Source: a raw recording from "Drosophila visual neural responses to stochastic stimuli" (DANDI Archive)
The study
The authors image neurons of the motion-detection circuit in the optic lobe of living fruit flies during visual stimulation, and manipulate single cell types to ask how input timing bears on the speed tuning of motion detection. T4 (light edges) and T5 (dark edges) are direction-selective; T4 receives excitation from Mi1 and Tm3 and inhibition from Mi4 and CT1.

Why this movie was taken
It is one of many recordings across genotypes, not chosen for what it shows. In this female, tetanus toxin blocks synaptic output of Mi4, and T4 and T5 express GCaMP6f (brighter when calcium rises). Two-photon, 930 nm. Left: fluorescence, fixed contrast. Right: dF/F against each pixel's 25th percentile in the clip, -100% (black) to +744.7% (white). 195 frames, 0 to 59.69 s, from the first 780 of 12762 raw frames, 4 averaged per frame (about 0.31 s); times assume 13 Hz (a header says 3 Hz, taken as an error). The stimulus during the clip and the scale are not recorded. Stored frames appear motion-corrected; black margins, jumps, horizontal stripes or uniform flicker may be artefacts. Smoothed 1 px; orientation may be rotated or mirrored. No structures are labelled.

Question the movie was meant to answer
With Mi4 output blocked, does calcium in T4 and T5 neurons change during the session, where and when?

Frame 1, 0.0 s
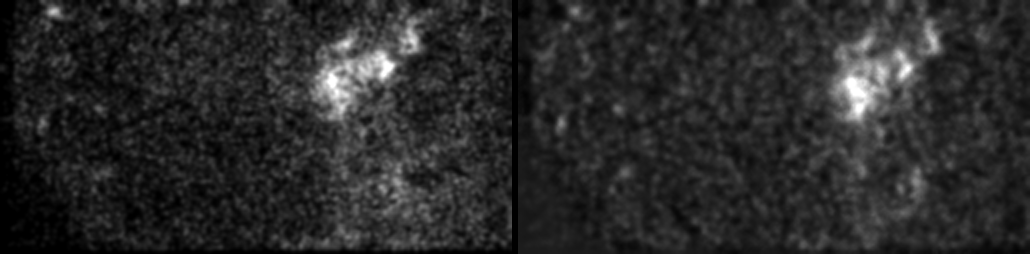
T4 and T5 are the first strongly direction-selective neurons in the fly's motion pathway. From other work, T4 dendrites in medulla layer 10 compare signals from neighbouring points in the eye: Mi1 and Tm3 excite, while slower Mi4 and CT1 inhibit at the trailing side of the receptive field, helping to suppress motion in the wrong direction. T5 does the same for dark edges in the lobula, with different inputs. Both send axons to the lobula plate, where four layers each represent one direction. Here tetanus toxin cleaves synaptobrevin in Mi4, so Mi4 may still respond to light but releases little transmitter; T4 loses one inhibitory arm, while CT1 remains.

At the start, one compact group of T4/T5 neurites already holds high calcium: GCaMP6f is bright in a cluster of small patches trailing off into a chain, and dF/F there is well above each pixel's own low baseline. Most surrounding neuropil is near rest. The patches are probably axon terminals or dendrites of cells viewing one part of space, but neither the compartment nor T4 versus T5 can be told apart. With the stimulus unknown, this could be a visual response or spontaneous activity, and one frame cannot implicate Mi4 loss.

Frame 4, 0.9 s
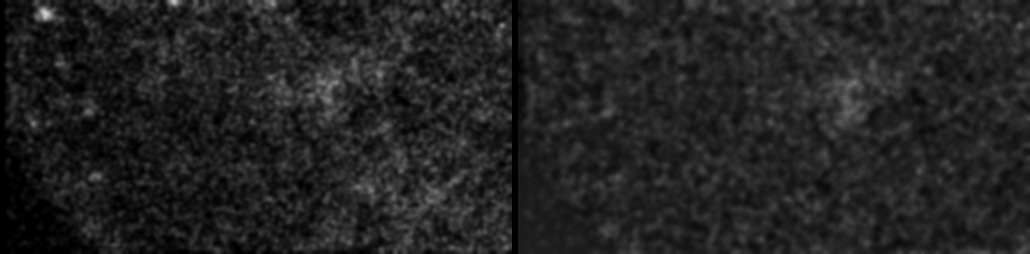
The active T4/T5 neurites are recovering from their calcium rise. In the main cluster about half of the initial rise remains at 0.3-0.6 s and a little under a third at 0.9 s, when a dim patch still stands out. Neighbouring patches fall faster, to about a tenth by 0.9 s, so different terminals or dendrites probably stopped receiving input at slightly different times. No neighbouring group lights up in turn within this second, but the clip opens with the response already under way, so these cells could be the end of an earlier sequence.

Probably the depolarisation had ended, voltage-gated calcium channels had closed, and pumps and exchangers were clearing calcium. GCaMP6f itself takes a few tenths of a second to release calcium (PMC5138832), so the real fall may be faster. A steady bright spot far from the cluster keeps its fluorescence, arguing against a general signal loss, although a small shift between 0.0 and 0.3 s could have blurred the cluster's shape.

These cells can therefore return towards rest without Mi4 output, but whether recovery is altered needs a control fly.

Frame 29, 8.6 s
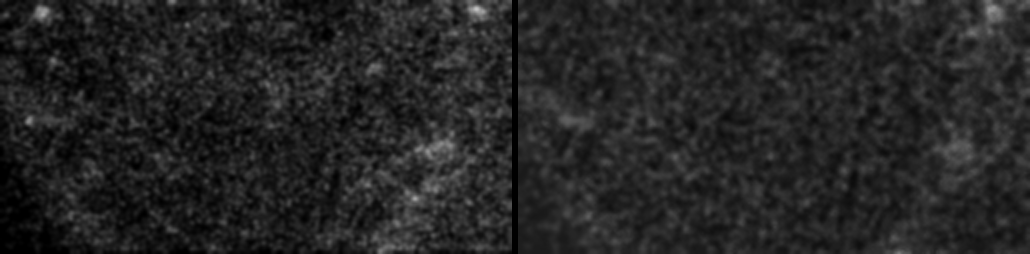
After several seconds near rest, T4/T5 neurites in different places raise their calcium. The first cluster is back in the background by 1.5 s, and no clear response appears anywhere through 8.0 s. GCaMP6f then brightens in a small spot at the edge of the field from 8.3 s, and by 8.6 s also in a patch of neuropil on the same side. The original cluster stays quiet, so the same cells are not simply firing again.

A visual trigger is likely, because other flies in this dataset, some with Mi4 intact, also begin to brighten at about 8-9 s. A faint rise across the whole field starts at the same time. It is at least partly stray light from a brightening display, because the unlabelled margin outside the neuropil soon brightens too, so it should not be read as calcium in every cell. The reference spots keep their places, so a sideways shift does not explain the new signals.

The long quiet period shows no large calcium fluctuations without Mi4 output, perhaps because CT1 inhibition remains and because the stimulus was not driving these cells.

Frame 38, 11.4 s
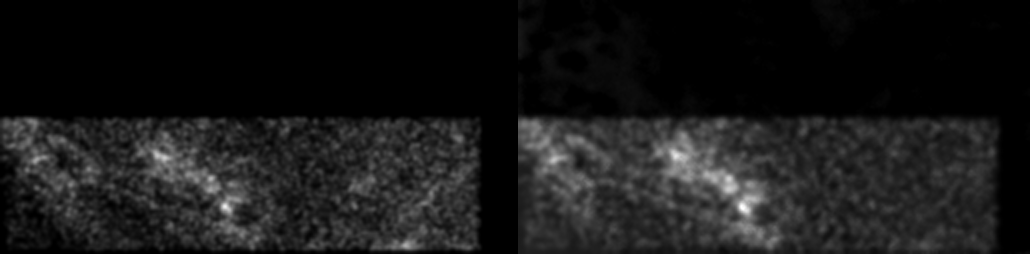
Calcium activity in T4/T5 moves to a new set of neurites and then starts to travel. The patch that was rising at 8.6 s grows into a band along that side, peaks at 9.5-9.8 s and fades by 11.1 s. Elsewhere only weak, brief rises accompany it.

A separate group, near rest at 10.5 s and faint at 10.8 s, reaches a strong GCaMP6f signal by 11.1 s. By 11.4 s that site is already dimmer, while bright patches extend from it as a chain toward neurites that were silent 0.3 s earlier, and neurites in the band along the neuropil border begin to rise too. Neighbouring cells activated one after another is what a moving edge would produce as it crosses their receptive fields. A second Mi4-blocked fly, whose brain hardly moves, shows a travelling response over the same half second, so the spread is probably neural. The blank region is missing data, more likely from a registration error than from the tissue moving half a field.

With Mi4 output blocked, these neurons can therefore still respond strongly and in sequence; whether direction selectivity is altered is not yet shown.

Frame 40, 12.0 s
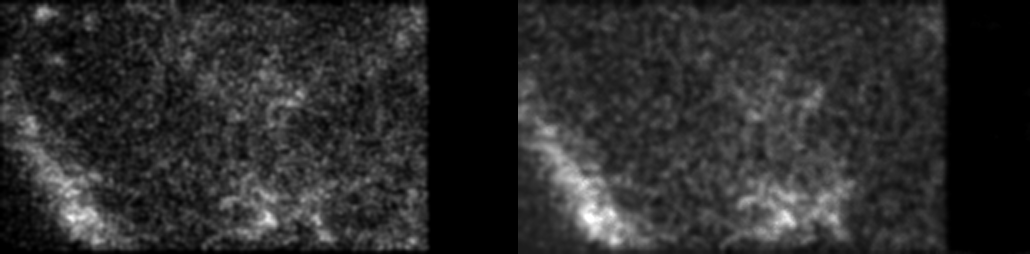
The wave of T4/T5 calcium keeps travelling, now along two tracks at once. In the row of clumps, the chain seen at 11.4 s fades as a ring of bright patches just ahead of it peaks at 11.7 s; by 12.0 s the near part of the ring has dimmed, its far side is still bright, and branching threads farther on have begun to rise. In the border band the peak moves along the band in the same 0.3 s steps. Each site rises within one or two frames and falls to a small fraction within about 0.6 s, as GCaMP6f in briefly depolarised terminals or dendrites should.

A moving visual edge is the likely cause: each column's T4 or T5 cells depolarise as the edge reaches their part of the eye, open voltage-gated calcium channels, then recover. Signals passing from cell to cell are not needed. Two tracks moving together suggest two copies of the retinotopic map, perhaps a dendritic layer and the axon terminals in the lobula plate. When the blank region clears at 12.0 s, the reference spots are where they were, so brain movement does not explain the progression.

The sequence survives without Mi4 output.

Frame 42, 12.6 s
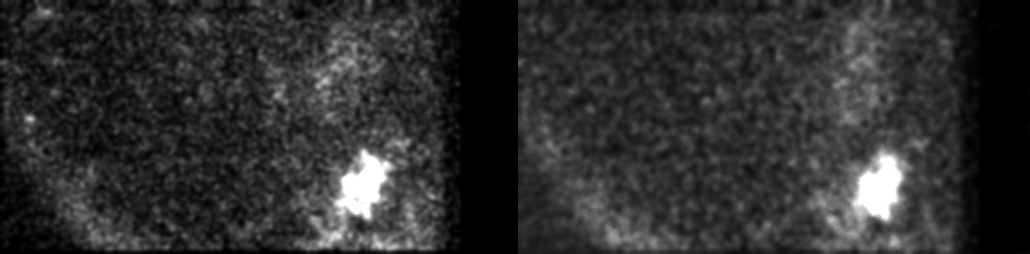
The travelling response reaches a compact clump of T4/T5 neurites, where calcium becomes strongest. A grainy cluster beyond the branching threads lights up at 12.3 s, and by 12.6 s a dense, solid body shines there, exceeding the top of the dF/F scale, so its true peak is hidden. The border band fades in step as its own wave reaches the far end, so two copies of the map are probably being crossed together.

Strong depolarisation has probably opened voltage-gated channels in tightly packed terminals or dendrites. A cell body rising into focus is less likely: the site takes its turn in a sequence, and the reference spots on the far side stay sharp and in place.

The stimulus can be guessed. Since about 8 s the unlabelled margin has brightened along with the field, which fits stray light from a display turning brighter, and T4 cells answer moving bright edges while T5 answer dark ones (PMC7069908). Much of this wave may therefore be T4, the cell type that loses Mi4 input. Other flies, including one with no circuit manipulation, show a travelling response in the same seconds, so the response does not depend on Mi4 loss.

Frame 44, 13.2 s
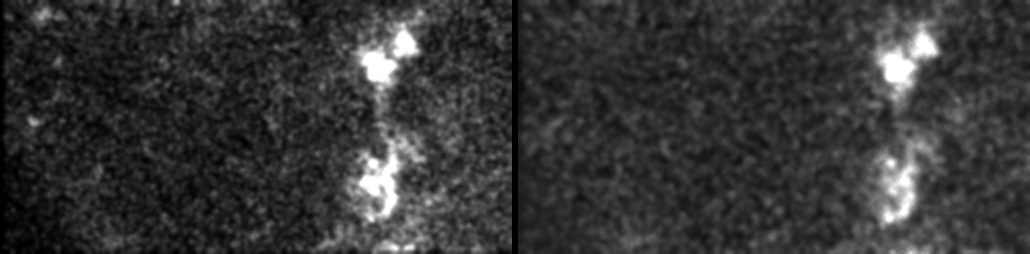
The T4/T5 response spreads from the dense clump to a second site. The clump is still bright at 12.9 s, when two compact swellings farther along are just beginning to rise, and by 13.2 s the swellings are at full strength and joined to the clump by a faint thread. As its brightest part falls below the top of the scale, the clump resolves into a hook of separate patches.

A patchy hook with a thread looks like a branching arbor with swellings rather than a cell body. The two sites may be parts of one neuron or neighbouring cells with aligned neurites. Calcium would not need to travel along the thread: electrical spread would take only milliseconds, so the lag of about 0.6 s between clump and swellings suggests that different cells, or differently timed inputs, drive them.

The reference spots stay in place and the rise at the swellings is graded over two frames, which favours real calcium entry over tissue moving into focus. Slight blurring at 12.9 s shows that some movement remains, so the exact onset is uncertain. Nothing here separates T4 from T5.

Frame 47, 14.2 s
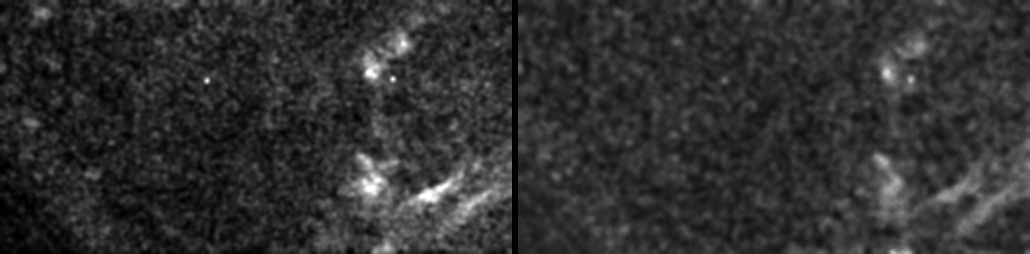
The T4/T5 wave moves on past the hook and swellings. Both lose about half of their calcium signal between 13.2 and 14.2 s while keeping their places, a rate that pumps, exchangers and GCaMP6f decay allow once channels close. A fine process joining them is clearest at 13.5-13.8 s, strengthening the case that they are connected swellings of one neuron, or of closely aligned neighbours.

Meanwhile neurites beside the hook take their turn. An oblique strand rises at 13.5 s and peaks at 13.8 s, and a nearly parallel strand farther out peaks at 14.2 s. This order continues the direction of travel seen since 11 s, so the strands were probably depolarised as the stimulus reached the cells they belong to. They look like a fibre bundle, possibly axons between the dendritic layer and the lobula plate. The reference spots do not shift, although a slightly different focal depth could contribute to their sharpness.

From the first clump to the last strand the wave takes about three seconds to cross the array. It completes that passage without Mi4 output.

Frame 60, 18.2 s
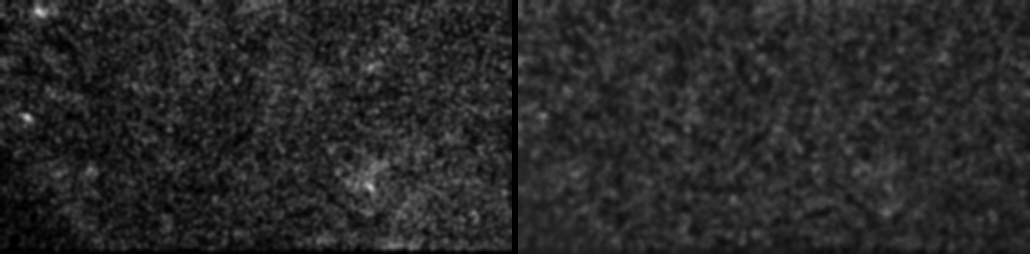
The T4/T5 neurites return to near-resting calcium, but not all together. The oblique strands fade first, losing most of their signal by 14.8 s and lingering as a faint thread until about 16.5 s. The hook region instead holds a plateau, close to half of its earlier peak, until 16.0 s, while the two compact swellings flicker weakly over the same period and then fade.

The hook dims steadily between 16.0 and 18.2 s while keeping its place. A plateau of nearly two seconds outlasts GCaMP6f decay from a single brief rise, so calcium probably kept entering, and then pumps and exchangers brought it down. The unlabelled margin stays bright through this time, so steady light may keep exciting some of these cells after the edge has passed. The brightest reference spots gain a little as the hook fades, so a small focus change may contribute.

Flies with Mi4 intact also keep some local activity for several seconds after the same wave, so the slow decline cannot be credited to Mi4 loss. Blocking Mi4 evidently does not lock these cells in a high-calcium state.

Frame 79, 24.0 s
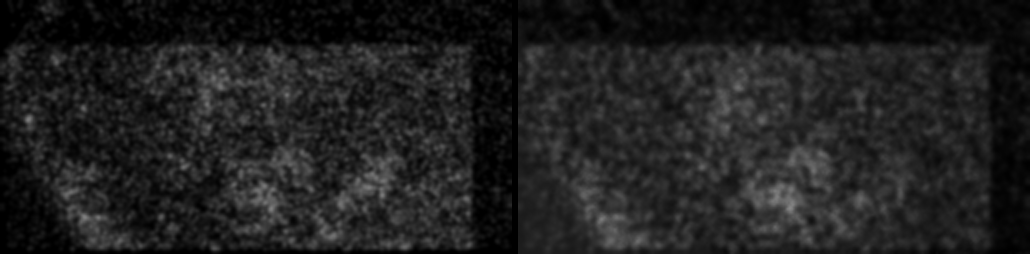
The T4/T5 neurites stay near resting calcium for about five seconds, then a second wave starts to cross the array. The last glow at the hook merges into the surrounding neuropil by about 20 s, and quiet lasts through 22.8 s, again showing no large activity without Mi4 output.

At 23.1 s one small patch brightens. By 23.4 s it is stronger and a second patch has joined it, by 23.7 s a group farther along takes over, and by 24.0 s that group is fading while neurites near the old hook begin to rise. The sequence runs the same way as the first wave but is weaker, and the border band shows only a faint glow. Sequential calcium entry in neighbouring columns fits a moving stimulus better than one wide-field flash. Blank margins hide the reference spots from 23.4 s, so exact positions are uncertain, but a second Mi4-blocked fly with little movement shows a weak wave in the same second.

This time the unlabelled margin is darkening, having begun to dim at about 21 s. If that reflects the display, a dark edge may be passing, which would favour T5, whose dendrites Mi4 does not contact in other work (PMC7069908).

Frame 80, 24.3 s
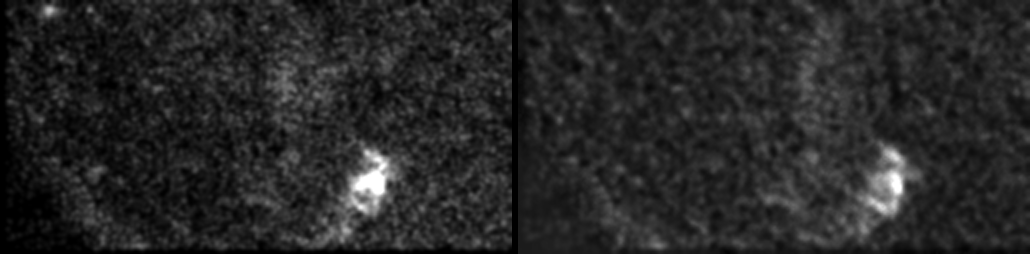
The second wave of T4/T5 activity reaches a compact clump of neurites, which now carries a strong GCaMP6f signal while the patches behind it fade. The clump rises about fivefold within 0.3 s, after showing only a weak rise at 24.0 s, and it occupies the place of the dense body and hook of the first wave. The same terminals or dendrites, or close neighbours, are therefore probably being reactivated as a second stimulus crosses the same part of the eye. A solid core with smaller patches around dark gaps looks like packed swellings.

The blank margins are gone, and the reference spots match their earlier pattern with only a few pixels' offset, so a new focal plane is an unlikely explanation. Depolarisation opening voltage-gated calcium channels could produce this rise, and GCaMP6f is fast enough.

Other flies, with and without Mi4 output, respond at this moment, so the trigger is almost certainly shared, though the display record is missing. The response is local and needs no Mi4 output.

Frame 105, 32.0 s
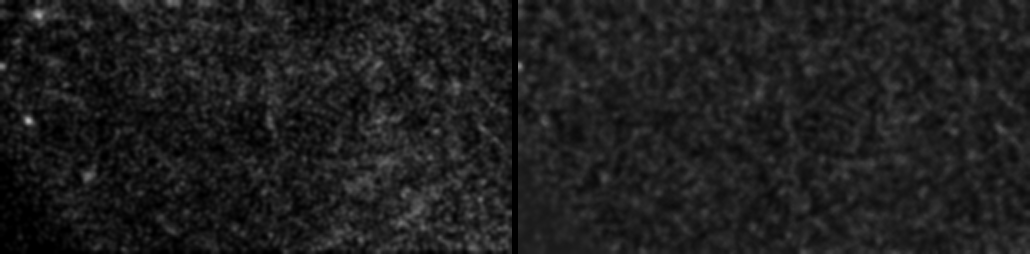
The T4/T5 neurites return to near-resting calcium, apart from one small group that stays weakly raised for several seconds. The clump stays near its peak at 24.6 s, falls by roughly half by 24.9 s and is only a diffuse glow by 25.5 s. That quick fall, roughly halving every 0.3 s, is what calcium clearance and GCaMP6f decay allow, and it contrasts with the plateau at the same place after the first wave. The two linked swellings and the oblique strands, which had joined the first wave, stay near rest this time, so the two stimuli drove overlapping but different sets of cells. T4 and T5 share lobula plate layers (PMC7069908), so a terminal clump could answer both bright and dark edges while other neurites answer only one; that is a guess here.

Beside the clump, a compact patch emerges at about 26 s, remains in nearly the same place through 30.8 s and is almost gone at 32.0 s. Its modest dF/F outlasts GCaMP6f decay from one brief rise, so it may reflect weak, sustained calcium entry in neighbouring neurites, although slow focal drift is an alternative. Without Mi4 output, most of these cells again stay quiet.

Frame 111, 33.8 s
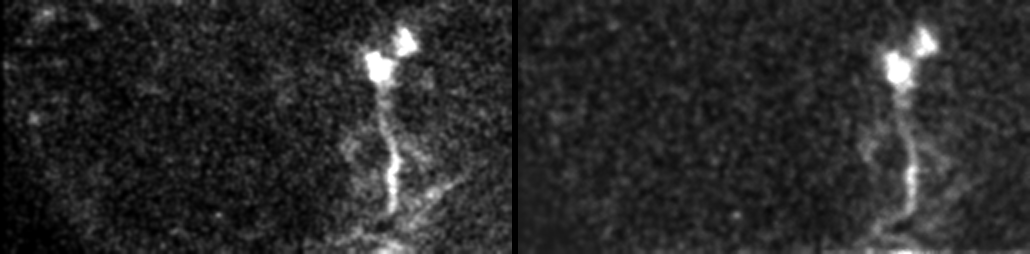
A third response begins, and it outlines an arbor of one T4/T5 neuron or a few tightly bundled ones. The neurites stay near rest through 32.9 s. By 33.2 s GCaMP6f brightens in oblique strands and a spot at the edge of the field, and by 33.5 s two compact swellings and the thin process linking them to that region appear. By 33.8 s the swellings and process are brighter in place, the larger swelling reaches the top of the dF/F scale, and finer side branches join.

These are the same swellings and strands that lit at 13-14 s, but in the opposite order: strands first now, swellings first then. That suggests the stimulus approaches from the other side. Depolarisation would cross the arbor in milliseconds, so the 0.3 s lag probably reflects different cells, not slow conduction. The swellings are probably axon terminals or dendritic clumps, where voltage-gated channels admit much calcium.

The reference spots stay in place, which favours real calcium entry. Other flies, including a control, respond at the same time, and the unlabelled margin is starting to brighten again, so a returning bright stimulus is the likely trigger, not Mi4 loss.

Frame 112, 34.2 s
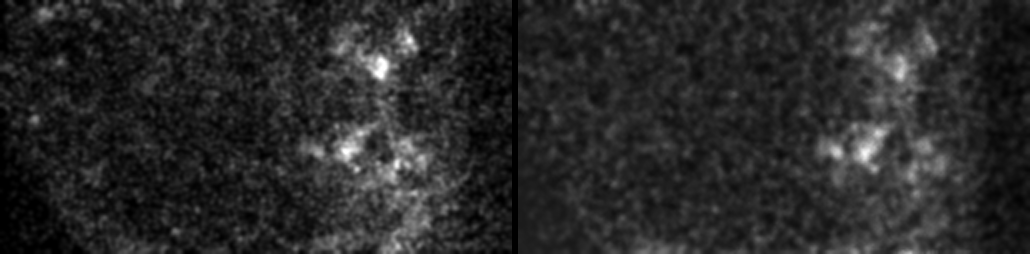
The T4/T5 response moves on from the arbor outlined at 33.8 s to its neighbours. By 34.2 s the two swellings have lost between a third and a half of their peak, the linking process about a third to a half, and the oblique strands about a third. Over the same 0.3 s, neurites on the far side of that process more than double their signal to become a cluster of bright patches, with weaker ones on the near side.

Clearance by pumps and exchangers, with GCaMP6f decay, can account for the falls, and new calcium entry in the next cells along explains the rise. The reference spots keep both position and pattern, so a change of depth or tilt is not needed. The order is the reverse of the first wave, which passed from the clump row to the swellings and then the strands.

The clump that shone at 12.6 and 24.3 s rises only weakly here, to about a quarter to two fifths of its earlier peaks, while the new patches lie beside it. So different neurites probably answer this stimulus, as expected if cells with opposite preferred directions are being driven. Mi4's own contribution remains untested.

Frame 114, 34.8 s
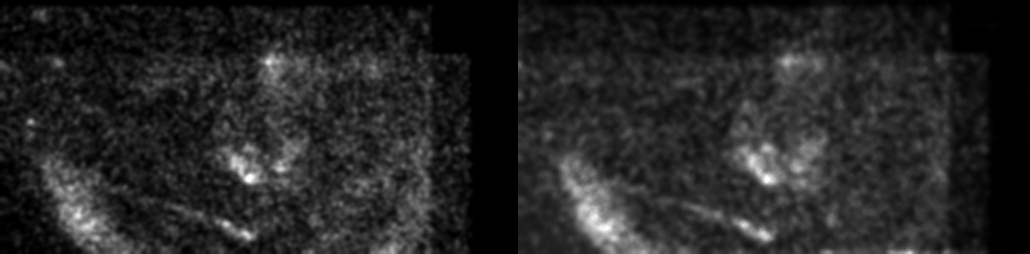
A wave of T4/T5 calcium now runs back across the array, opposite to the earlier two. The patches seen at 34.2 s fade as a ring of bright patches peaks at 34.5 s, and by 34.8 s two clumps farther over have taken its place. In the border band, activity starts at the end where the first wave finished and spreads back along the band. Each site takes its turn and then decays, so the rearrangement is best explained by successive columns being depolarised by a stimulus moving the opposite way.

The clumps do not retrace the earlier path. They form a row just beside the one used at 11-12.6 s, and each row is nearly silent, or much weaker, when the other is active. From other work, opposite directions are represented in different lobula plate layers (PMC7069908), so the two rows are probably neighbouring layers of axon terminals. The border band is crossed in both directions, as a dendritic layer with mixed subtypes would be.

The reference spots match their usual pattern at 34.5 s. A smooth process with a brighter end, probably an axon with a terminal swelling, is also active in both frames. Direction-specific sites thus persist without Mi4 output.

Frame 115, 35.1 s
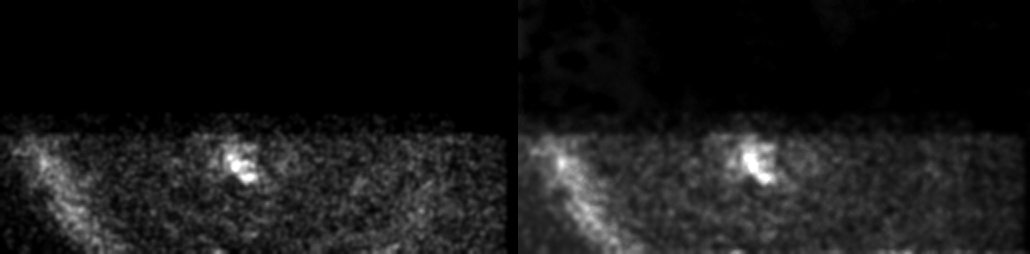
The returning T4/T5 wave advances another step, and the leading clump gains calcium. The clump with an oblique row of swellings keeps almost the same pattern and place from 34.8 s, but it is brighter, reaching the top of the dF/F scale. Preserved shape with rising brightness fits continued calcium entry into the same terminals or dendrites.

The site passed just before, the ring of 34.5 s, has fallen to about a third of its peak. In the border band the part that was brightest at 34.8 s dims slightly while the next stretch more than doubles, so the band is not simply fading: its peak is still moving along. Both tracks therefore continue the reversed order.

The smooth process with its swollen end drops to a quarter within 0.3 s, fast for GCaMP6f decay, so a small misalignment may add to its loss. The large blank region hides the reference spots and much of the neuropil, so exact positions are less certain at this moment. A second Mi4-blocked fly with no such gap shows clumps lighting at the same time in the matching row, which supports a neural origin. Mi4's contribution stays unknown.

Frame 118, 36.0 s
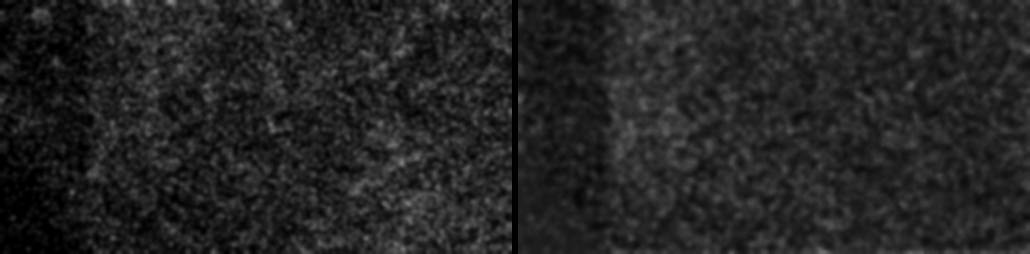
The T4/T5 wave reaches the end of its path and the neurites return to low calcium within about a second. The bright clump of 35.1 s falls to about two fifths at 35.4 s and to about one sixth by 35.7 s, a roughly exponential decline at the pace expected of calcium clearance and GCaMP6f decay. At 35.4 s a dimmer chain of swellings still lights ahead of it, toward the border band, and the last stretch of the band itself peaks then. Both fade by 35.7 s, so the activity ran off the far side before it stopped.

No sudden change of focus is needed: channels probably closed in each group soon after the stimulus passed, and pumps removed the calcium. The reference spots are hidden until 36.0 s, when they reappear in their usual places. By then the blank margin is nearly gone and dF/F is low throughout.

Without Mi4 output these cells recover promptly after a strong response, within the limits of the indicator. Whether they recover as fast as in a normal fly cannot be read here.

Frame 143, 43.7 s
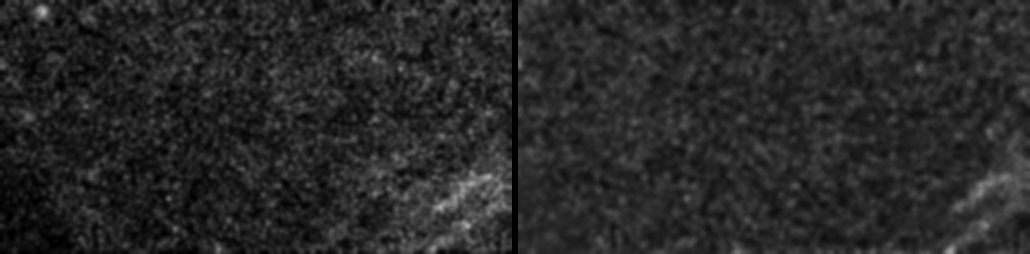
A small set of T4/T5 neurites in one corner of the neuropil probably carries raised calcium for several seconds, while the rest stay near rest. The whole field is quiet at 37.2 s. A faint patch appears by 38.5 s and becomes an oblique strand by 40.0 s. A roughly parallel strand farther inward is brightest at 42.5 s, with one strong spot that may be a swelling, and by 43.7 s both strands show, dimmer.

The raised signal outlasts GCaMP6f decay from one brief rise, so channels would have to keep opening or reopen, perhaps in neighbouring bundles at different times. The distant steady spot barely moves, arguing against a large sideways shift. However, small spots near it sharpen at 42.5 s and soften by 43.7 s, so slow focal drift through labelled fibres could explain much of the gradual appearance and the change of strand.

Most cells remain quiet without Mi4 output, but a cause for this local signal cannot be assigned.

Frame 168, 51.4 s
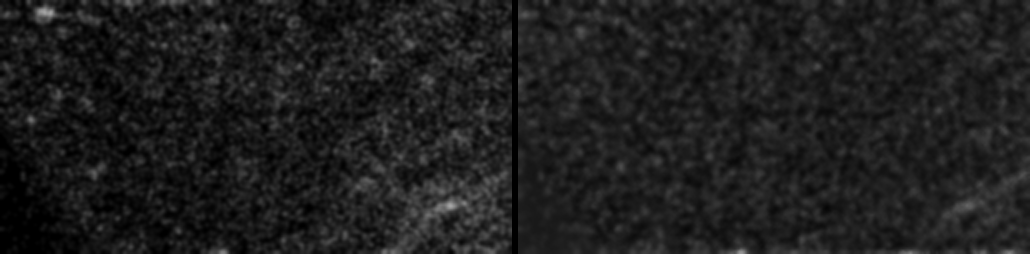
The same corner group of T4/T5 neurites settles to low calcium and then rises again, though weakly both times. Both strands are still raised at 44.9 s, mostly fade by 46.2 s and are lost in the background by about 47.5 s. A short, brighter segment, perhaps a swelling, then emerges in nearly the same place at 49.8 s, peaks at 50.5 s and by 51.4 s is dimmer, continuing as a thin strand toward the edge. Recurrence at one site could mean that the same bundle was depolarised twice, with slow focal drift as the alternative.

What is absent matters more. Between about 46 and 48.5 s a control fly and two other Mi4-blocked flies show another travelling response, while the background light falls here as it does in the others. In this fly the array stays at its quiet level. Because two other flies with Mi4 blocked do respond, Mi4 loss alone does not explain the silence; the responsive layer may lie outside this focal plane, or this fly may respond weakly.

At 48.9 s a faint patch and a thin curved process appear briefly. The patch lies where the wave of 23.1 s began, so this may be a trace of the same event, but it is close to noise.

